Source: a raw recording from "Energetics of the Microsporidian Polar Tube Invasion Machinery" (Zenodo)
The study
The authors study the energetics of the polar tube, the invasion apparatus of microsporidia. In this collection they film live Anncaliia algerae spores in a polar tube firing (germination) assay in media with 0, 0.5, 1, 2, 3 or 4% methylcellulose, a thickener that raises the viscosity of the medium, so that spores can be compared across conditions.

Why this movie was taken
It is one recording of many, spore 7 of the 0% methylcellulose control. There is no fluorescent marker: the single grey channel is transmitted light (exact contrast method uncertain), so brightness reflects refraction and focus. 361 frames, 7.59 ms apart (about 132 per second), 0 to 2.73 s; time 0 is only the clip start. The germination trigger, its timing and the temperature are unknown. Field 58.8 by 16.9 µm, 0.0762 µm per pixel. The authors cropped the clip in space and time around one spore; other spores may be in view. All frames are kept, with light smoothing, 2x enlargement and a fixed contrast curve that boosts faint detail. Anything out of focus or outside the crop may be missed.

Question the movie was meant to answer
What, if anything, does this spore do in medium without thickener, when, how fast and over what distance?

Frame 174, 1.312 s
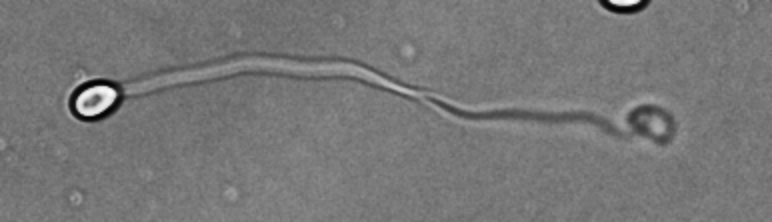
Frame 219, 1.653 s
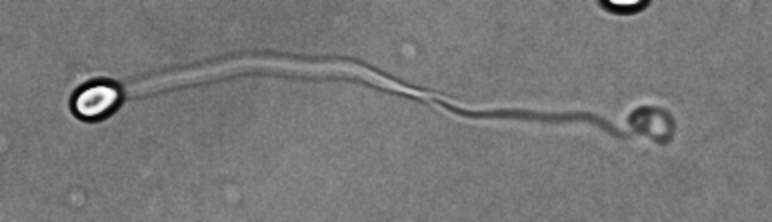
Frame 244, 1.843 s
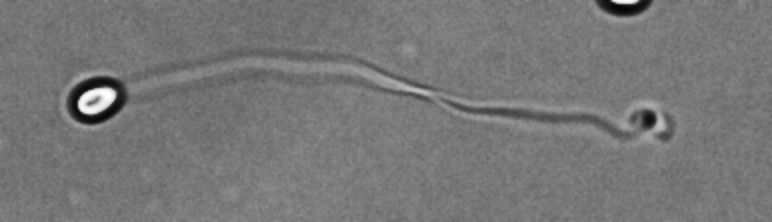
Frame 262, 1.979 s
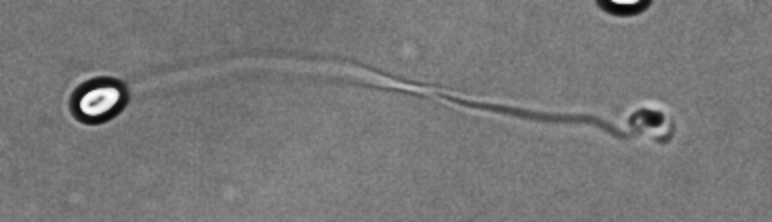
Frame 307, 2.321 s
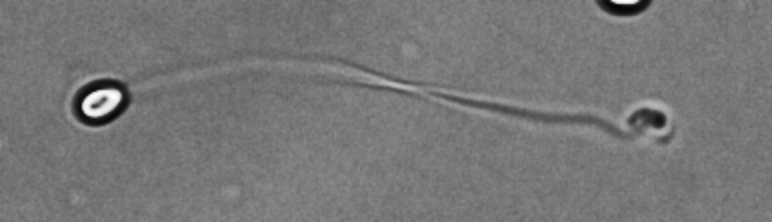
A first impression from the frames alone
After about a second at rest, a dark body appears at the tube's end while the shaft snaps straighter and the spore moves. Seen: between 1.829 and 1.843 s a compact dark body appears inside the terminal loop. The mid-distal shaft shifts sideways about 0.5 µm within some 40 ms, the proximal tube loses about a third of its contrast, and the spore then moves about 0.2 µm toward the tube. The neighbour's focus is unchanged, so the motion is real. Established: sporoplasm emerges from the tip after a static phase. Inference: this could be an incomplete cargo release, or a mechanical instability in which a strained coil flips and leaves a segment end-on. Against a free droplet, the body lengthens instead of rounding up, and a similar dark knob appeared while the end was curling at about 0.70 s.

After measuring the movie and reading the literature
A parasite's cargo release may stall halfway
In one parasite spore, about a second after it fired its hollow tube, a small dark body appeared at the tube's tip, the tube snapped straighter and the spore was tugged forward, resembling the start of cargo release in three sibling spores, but no round droplet formed in the 0.9 s left of the clip.

A microsporidian spore infects by firing a hollow tube and pushing its living contents, the sporoplasm, out of the far end. This spore fires, its tube ends in a curled loop, and little happens for about a second. At 1.83-1.84 s a compact dark body appears inside the loop. Over the next 40 ms the shaft straightens by about 0.46 um, and the spore, some 40 um away, starts toward the tube at about 2 um/s: 0.14 um within 70 ms, then a creep to 0.40 um. The neighbouring spore keeps its position and focus, so this is motion, not stage or focus. One correction: the spore was creeping and the shaft slowly straightening beforehand.

What caused it is untested: cargo is unlabelled, there is one focal plane, and this is one spore. Of five other movies opened, three show full cargo release. Each begins with a dark body at the tip, and the tube fades and the spore is drawn toward it. Early body size overlaps that in the two siblings measured. But full release removes 48-62% of shaft contrast for good and gives a larger body, round where fully in view. Here the distal shaft dims by 5-20% and partly recovers, the spore moves 0.4 um against 2.5-3.4 um in the two siblings measured, and the darkest part of the body shrinks at steady focus. None of the five shows a stalled release.

So two readings remain nearly level. A release that began and stalled is slightly favoured (about 45%), because the onset resembles known releases and the shaft dims. A strained coil flipping over (about 42%) explains why part of the loop vanishes and returns, why total darkness shows no net gain, and the earlier slow straightening. Total darkness cannot settle it: only one of three genuine releases rises at onset. The shared order of events is also weaker than it looks, since in spore 3 the spore had shifted about 0.16 um before its body appeared.

The study used these clips for tube length, and its text discusses paused then abrupt cargo expulsion. The nearest paper opened, Jaroenlak et al. 2020 (PMC7526891), describes a static phase of about 0.8 s, cargo emergence, 3% shortening in this species, and incomplete firings without cargo. A release stopped midway was not found in the passages read or in four searches. Fluorescent nuclei or membrane in the same assay would decide.

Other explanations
1. Coil flip with no cargo (about 42%; inferred, not excluded). A strained terminal coil or stuck kink lets go and the free end lies over the loop, partly end-on. For: the loop's top arc vanishes at f244-246 and returns by f250; total loop darkness does not rise (214 at f242, 169 at f244, 208 at f258); the shaft had been slowly straightening; end-on segments make dark knobs (standing knob in spore 3). Against: the body is about three times the area of, and darker than, the knob at f90-92, though focus differed; a flip does not obviously dim the whole shaft. Total darkness cannot decide: in the 3 genuine releases it rises at onset in 1, stays flat in 1 and falls in 1.
2. Shaft peeling off the glass, contrast changes from the tube moving in depth (about 8%). For: partial contrast recovery and sideways motion. Against: the tip changes first.
3. Stage or focus artefact (below 2%). Against: neighbour position and focus unchanged.
4. Ordinary full release cut off by the clip end (about 3%). Against: in the 3 siblings the droplet forms within about 0.1 s.

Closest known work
Nearest, opened: PMC7526891 (passages). Three phases in A. algerae: extension, static phase 790 +/- 360 ms, round cargo emerging at the tip; then 3% shortening. Some firings are incomplete with no cargo at the tip. Same: timing, tip event, shortening. Different: incomplete events are stuck in phase 1 or 2. What is left as new: a possible stop in the middle of phase 3, in one spore, cause unproven.
PMC10942582 (passages opened): two-stage cargo movement with abrupt final expulsion; no stalled release in the passages read.
PMC10931468 (passages opened): V. necatrix tubes narrow when emptied and shorten after cargo emergence; 9% of firings eject no sporoplasm and do not shorten.
PMC10865828 (title and opening only): sporoplasm membrane origin.
Frixione 1992: cited in PMC7526891 for shortening and incomplete firing; not opened.

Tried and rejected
Total loop darkness as a cargo measure: not discriminating, 1 of 3 known releases rises at onset. First distal ridge measurements were misplaced and replaced in a check. Spore registration after about f330 failed with refocusing. Spore bright area as a buckling test: unchanged, but too coarse to exclude it.
The claim that siblings share the order tip, shaft, spore was narrowed: it holds in spore 12 (body f125, spore from f128), but in spore 3 the spore's centroid had already moved about 0.16 um by f262, before the body at f264. Spore movement in 0.5% spore 2 was seen on the sheets but not measured, because that field drifts.
Could processing have made it? The contrast curve compresses dark values, so darkness and area are only roughly comparable, and movies differ in focus and pixel size. Spore 3 is a digitally straightened strip. A single focal plane cannot tell a flat body from an end-on tube. None of this could create the sudden coordinated motion beside a still neighbour.

